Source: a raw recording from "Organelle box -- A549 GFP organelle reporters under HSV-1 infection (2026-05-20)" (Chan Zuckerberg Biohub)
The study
Live A549 human lung adenocarcinoma cells, each well carrying one GFP-tagged organelle marker, were left uninfected or given mCherry-tagged herpes simplex virus 1 at MOI 3 and imaged every 3 hours on a spinning-disk confocal.

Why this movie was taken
It is one field of the uninfected control (well D4, 9 fields) for the EEA1 marker, for comparison with infected fields from well C4. It was not chosen for what it shows and may be uneventful. Top left: GFP-EEA1, early endosomes, a maximum projection that may miss part of the cells' depth. Top right: label-free phase reconstructed from brightfield, one plane. Bottom left: the virus's mCherry channel, one plane; no virus was added here. Bottom right: Hoechst (DNA), one plane. Eight frames, at 0, 3, 6, 9, 12, 15, 18 and 21 h after virus was added to the infected wells; 0.349 µm per pixel. Contrast is fixed, with gamma 0.7 on fluorescence; the brightest parts can saturate. Bleaching, drift and focus are uncorrected. Cells can move, divide or detach unseen between frames, so single endosomes cannot be followed. Fields of one well may overlap and are not independent replicates.

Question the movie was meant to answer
Without virus, how do early endosomes, cell shape, nuclei and cell number look over 21 h, and does anything change?

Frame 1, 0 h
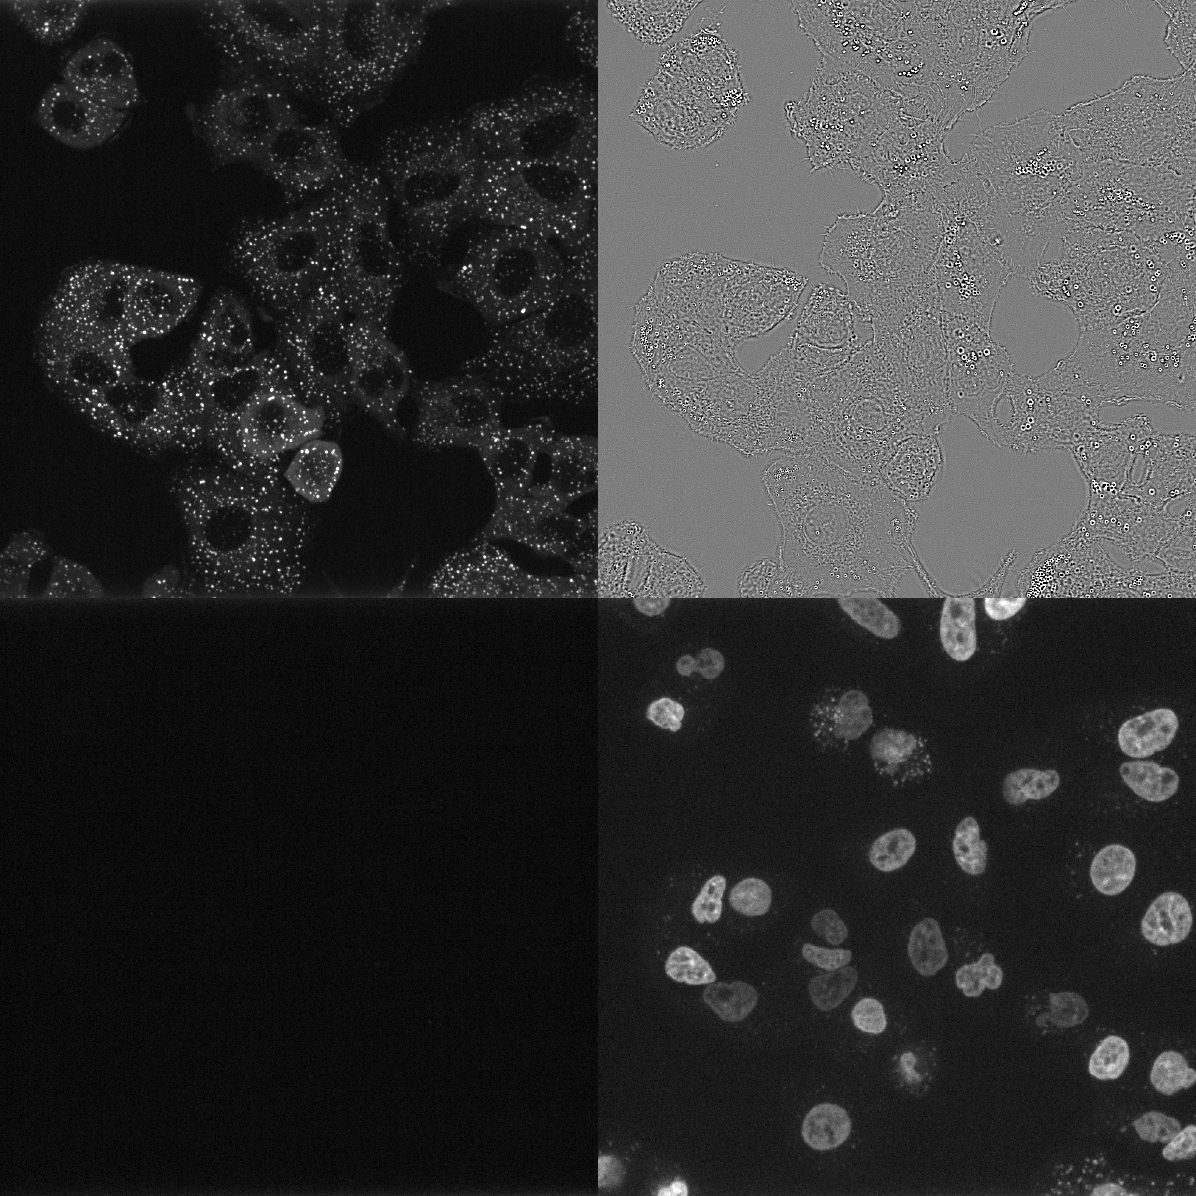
These A549 cells, derived from a lung adenocarcinoma, grow as flat epithelial islands and continually take in membrane and fluid. In other work, Rab5 and PI3P recruit EEA1 from the cytosol onto early endosomes, where it tethers incoming vesicles for fusion before cargo is recycled or sent to lysosomes. GFP-EEA1 therefore reports both a membrane-bound pool and a free one. The experiment asks how this system behaves over 21 h without HSV-1, so that infected cells can be judged against it.

At the start, the early endosomes look dispersed: discrete EEA1 puncta fill the cytoplasm out to the cell margins, over a faint cytosolic haze that spares the nuclei. Expression differs between cells, and one small, compact cell at an island's edge is especially bright, probably partly because it is thicker. The cells are spread and joined, with open ground left to occupy; refractile granules clustered in several are possibly lipid droplets or other vesicles. Most nuclei are oval interphase nuclei with dark nucleoli, and none is clearly mitotic. A few are lobed or fragmented, suggesting the nuclear abnormalities common in tumour lines, or damage. Hoechst specks beside some nuclei could be dye in acidic organelles, cytoplasmic DNA or engulfed debris. The virus's mCherry is absent, as expected.

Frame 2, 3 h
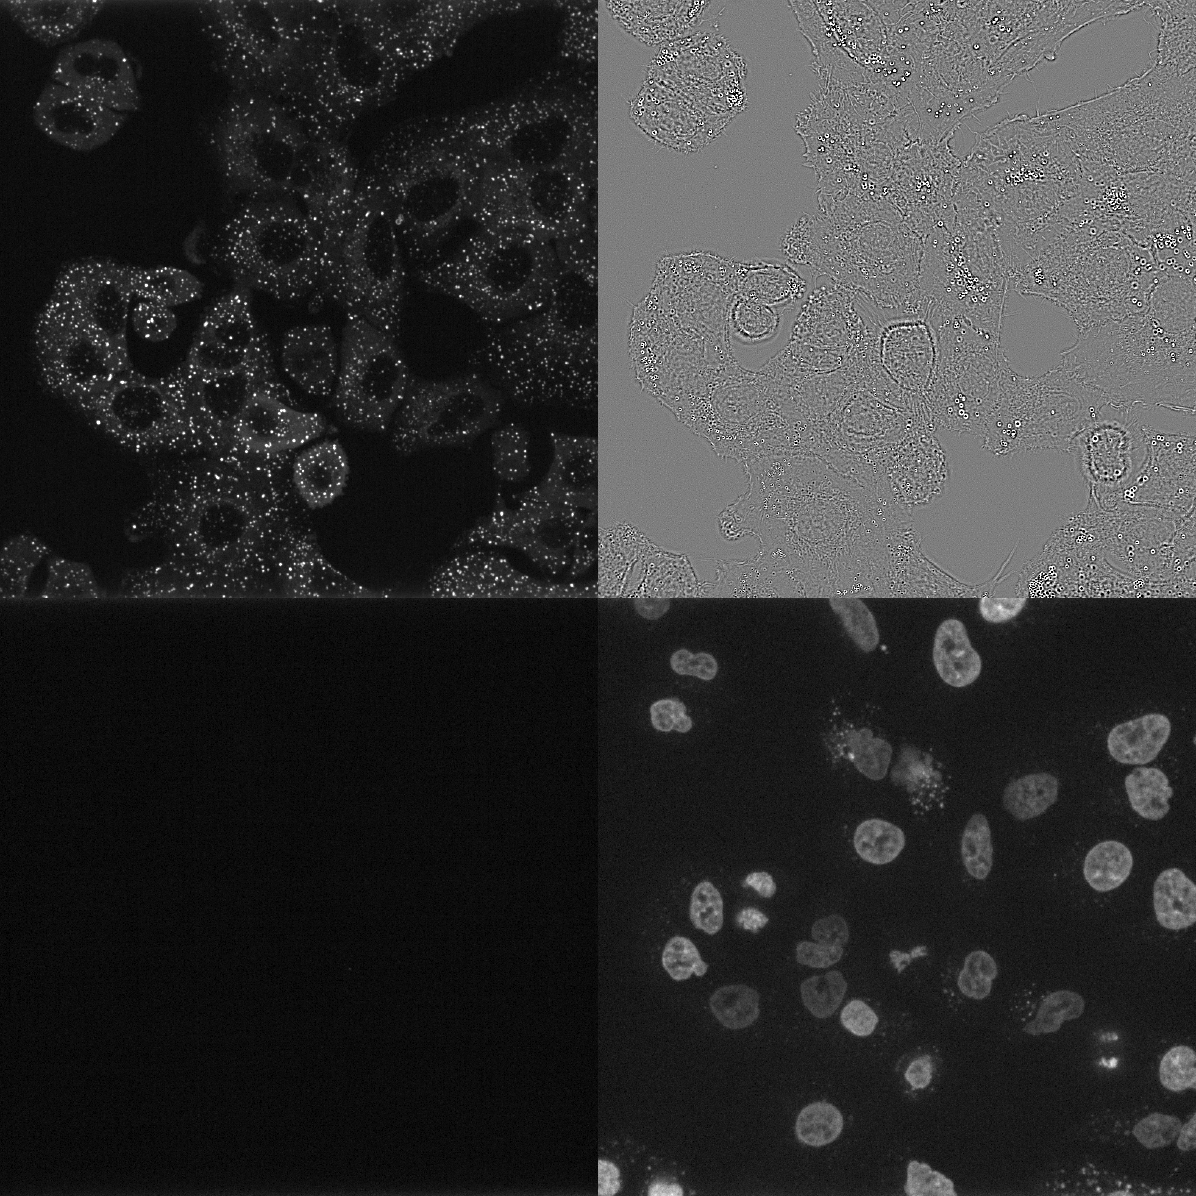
The population is proliferating: three cells have entered or passed through division since 0 h. In one, anaphase has pulled the chromosomes into two compact parallel plates; another has rounded up around a condensed, irregular chromosome mass, probably prometaphase or a poorly aligned metaphase. A third has split into two small adjoining cells with dense nuclei that have not fully re-expanded, so it is in telophase or just past it. A single round nucleus lay there at 0 h.

EEA1 puncta persist in the rounded cells and appear in both new daughters, so early endosomes are shared out without dissolving. In other human cells RAB5 endosomes cluster at the spindle poles early in mitosis and later move along spindle microtubules (PMC6163544), and U2-OS cells divide labelled endosomes unequally, about 70:30 on average (PMC3056740), so sharing need be neither even nor purely random.

Interphase cells keep dispersed EEA1 puncta while their margins spread over open ground: the upper gap has shrunk by almost half, and the other gaps more modestly. Some lobed nuclei have become smoother, which suggests deformation or rotation and weakens my earlier suggestion of damage for those cells. The virus signal remains absent.

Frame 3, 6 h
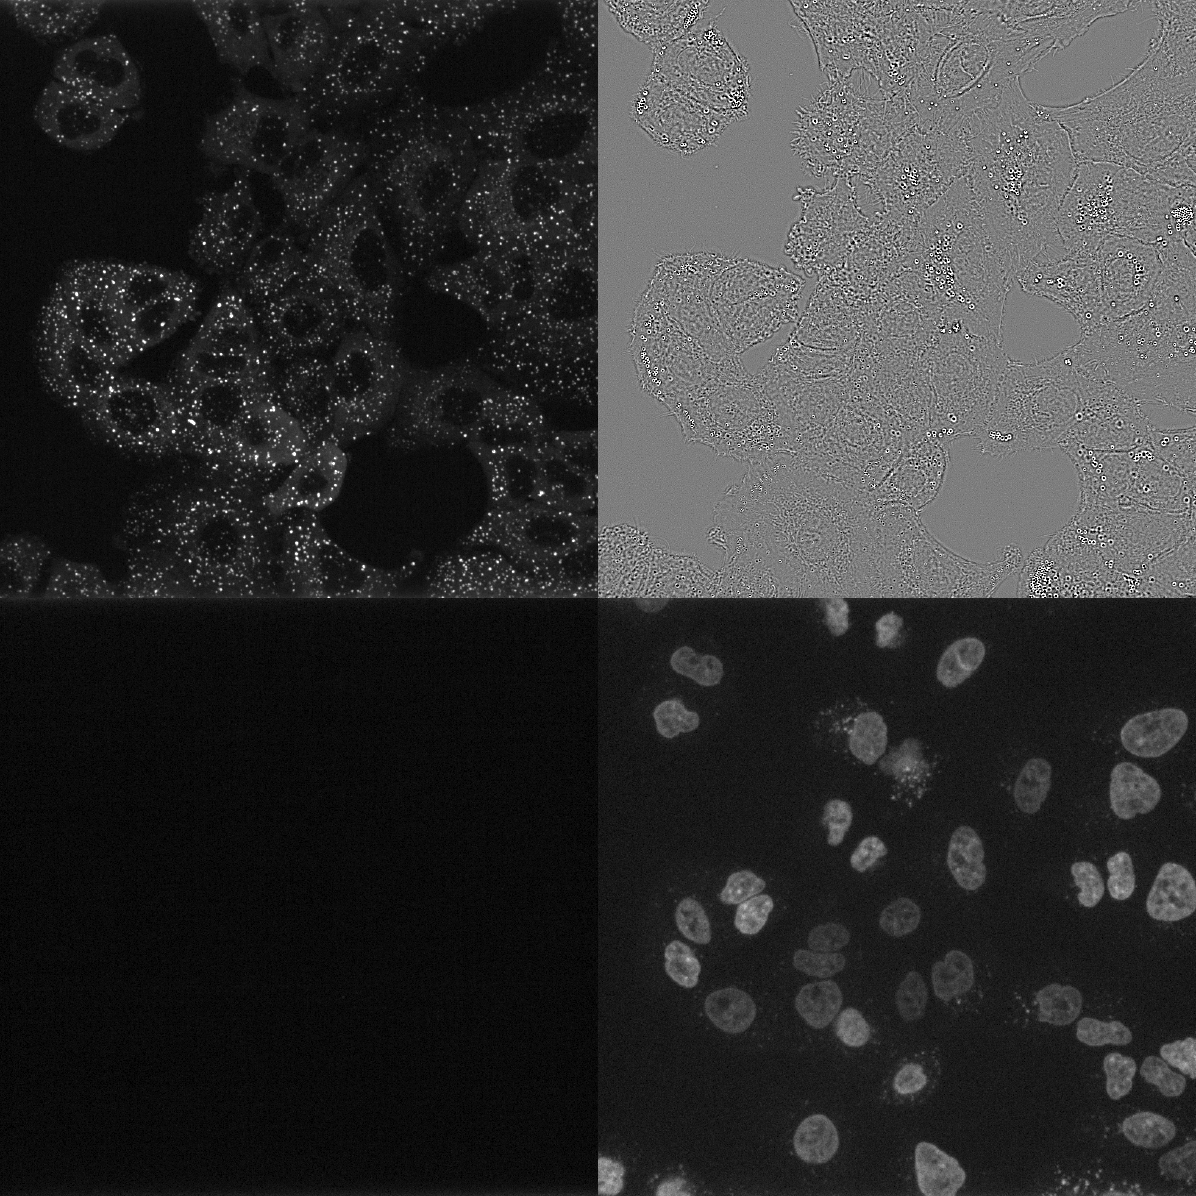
The A549 cells are moving quickly through division and back into interphase. All three divisions seen at 3 h appear complete: the telophase nuclei have enlarged and their cells have flattened back into the island, while the anaphase cell has been replaced by two spread cells. Two dim interphase nuclei now flank the site of the irregular chromosome mass, so that mass was probably in prometaphase and satisfied the spindle checkpoint rather than arresting.

Other cells probably divided wholly between frames. In at least three places a single large nucleus has given way to two smaller, often indented ones, as expected while daughter nuclei are still re-expanding; migration could confuse some pairings.

The daughters carry dispersed EEA1 puncta, so the early endosome population persists through division and re-spreading. The compact bright cell at the island's edge has also spread and dimmed, supporting thickness as part of its earlier brightness. The virus signal remains absent.

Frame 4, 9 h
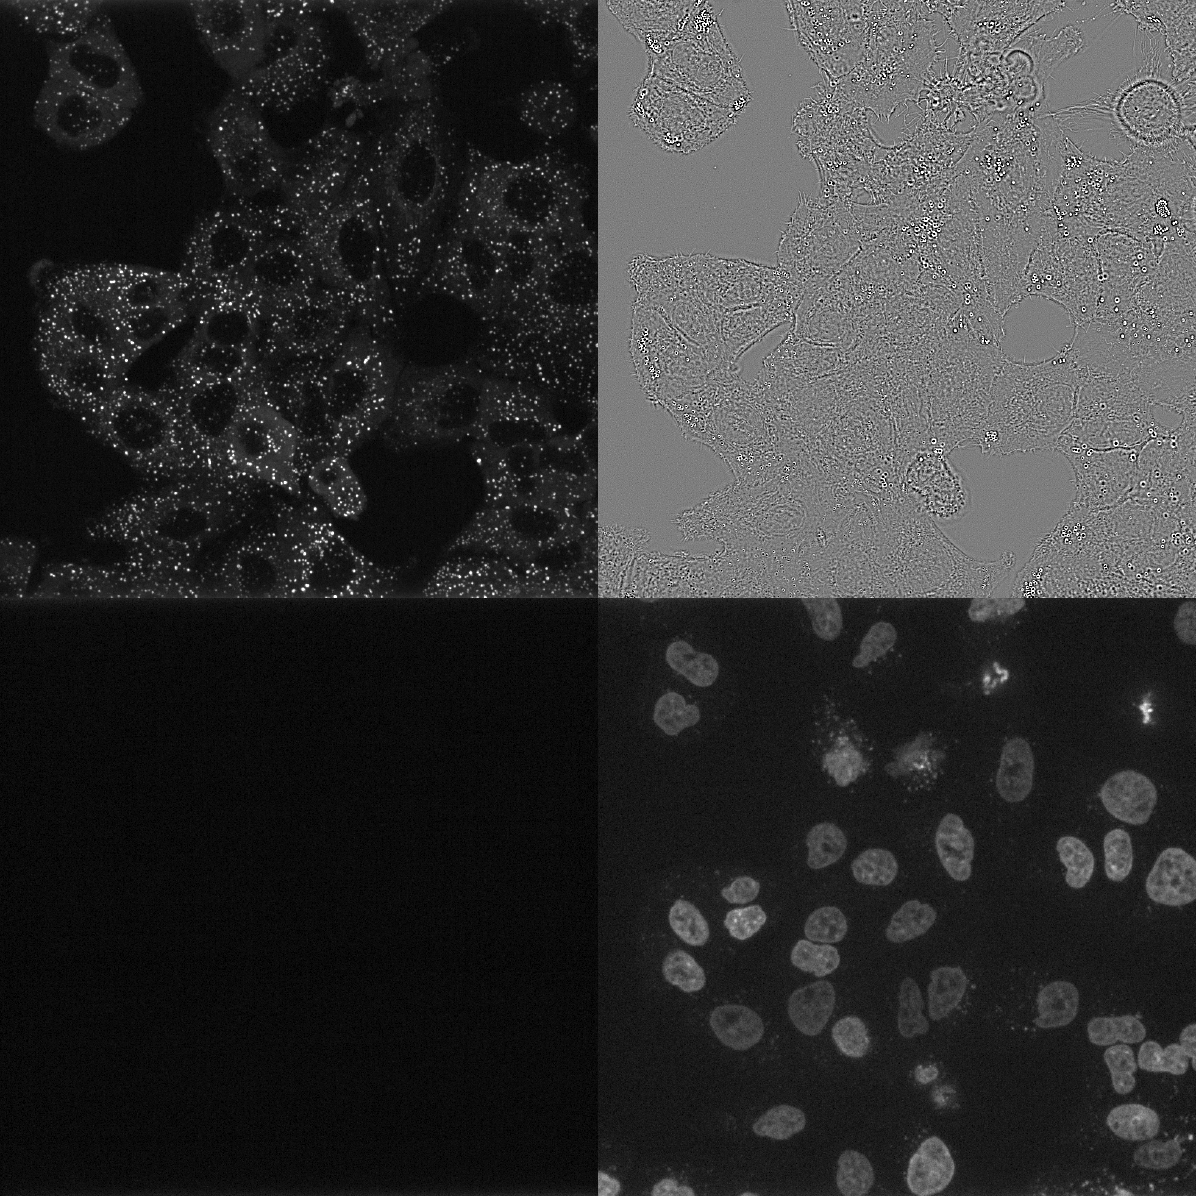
The A549 cells are still cycling, but one now looks unhealthy even without virus. A cell with a large oval nucleus at 6 h has rounded up on radiating retraction fibres, its chromosomes condensed into a compact, bright mass. It is probably near metaphase, and its EEA1 puncta remain. A second cell, probably the one with the creased nucleus, now has broken clumps of bright DNA and blebs, with unusual bright EEA1 bodies nearby. That could be early apoptosis or disordered prometaphase; whether it recovers should help decide.

The compact, EEA1-bright cell beside the lower gap has contracted and become waisted, and its single nucleus of about 140 µm² now appears as two small bodies of about 50 and 60 µm². It has probably just divided, with one daughter nucleus partly out of plane; fragmentation or a lobed nucleus is less likely but not excluded. Its EEA1 puncta remain distinct.

Several of the small paired nuclei from 6 h have enlarged and smoothed, supporting recent division and re-expansion in early G1. Most interphase cells keep dispersed EEA1 puncta, so early endosome organisation shows no population-wide change. The virus signal remains absent.

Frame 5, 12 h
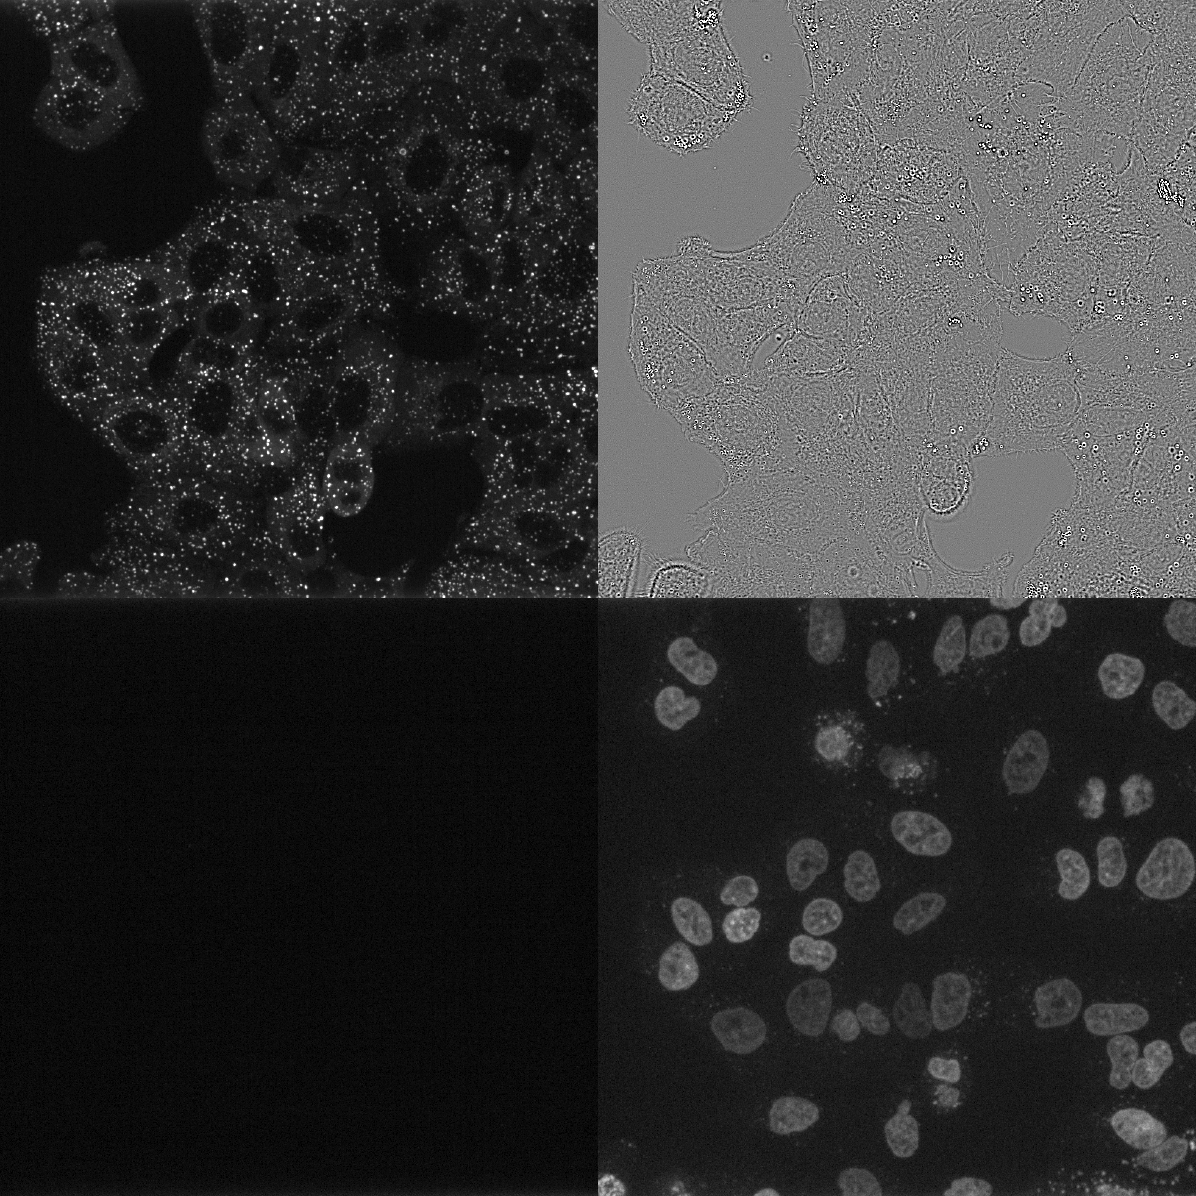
The A549 cells are still dividing, and the rounded cell on retraction fibres has completed mitosis: two interphase nuclei now sit near its site in flattened cells. At the lower-left edge two cells have rounded up, and one holds condensed, thread-like chromosomes, probably prophase. The large round nucleus below the completed mitosis has given way to two small, irregular nuclei in compact cells rich in EEA1 puncta, probably newly divided. A small pair in the EEA1-bright central cell probably arose the same way, although a lobed nucleus could look similar.

The cell with scattered DNA clumps, blebs and bright EEA1 bodies no longer shows them. Flat cells fill its place, near a pair of nuclei and a multilobed nucleus. This favours a disordered mitosis over apoptosis, but unseen detachment remains possible. The contracted cell by the lower gap is still attached, and EEA1 is excluded from two clear nuclear profiles, supporting two daughters or a binucleate cell.

Spreading cells have almost completely closed the upper gap, partly with the daughters of the rounded cell, and the central gap has narrowed by about a third since 9 h. Early endosomes stay dispersed across the population, and no viral signal appears.

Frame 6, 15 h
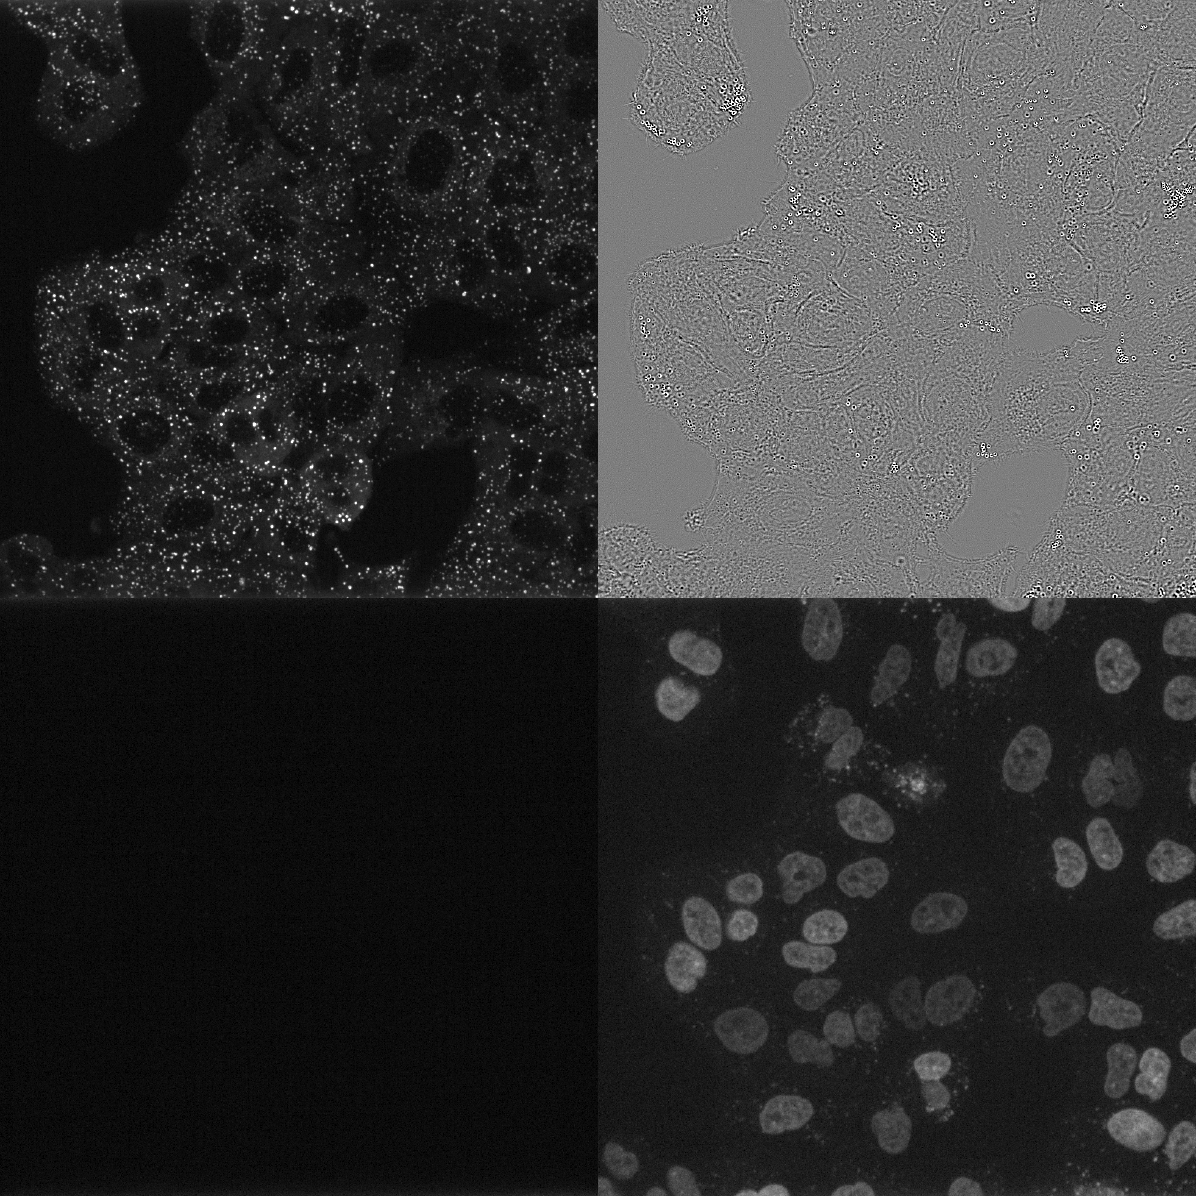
The A549 cells are still completing divisions between frames: at least three nuclei inside the islands at 12 h now have pairs in their place. A compact, brightly stained nucleus ringed by Hoechst specks has become two dim, touching nuclei in a flattened cell area, and two large interphase nuclei elsewhere have each given way to two smaller ones. At the lower-left edge the rounded cells have flattened and smooth interphase nuclei have replaced the condensed chromatin, so mitosis has probably been completed there too. No cell is caught in mitosis. The small irregular pair from 12 h has enlarged and smoothed, supporting recent division.

The contracted cell by the lower gap has re-spread around two larger, smoother nuclear profiles, as expected if it had divided, although a binucleate cell remains possible. The central gap has changed shape but hardly changed in area, so closure has paused there, while the lower gap has narrowed slightly.

One cluster of Hoechst specks occupies the same region as refractile granules, which fits dye in vesicles, but the two do not match granule for granule. Early endosomes remain dispersed, and no viral signal appears.

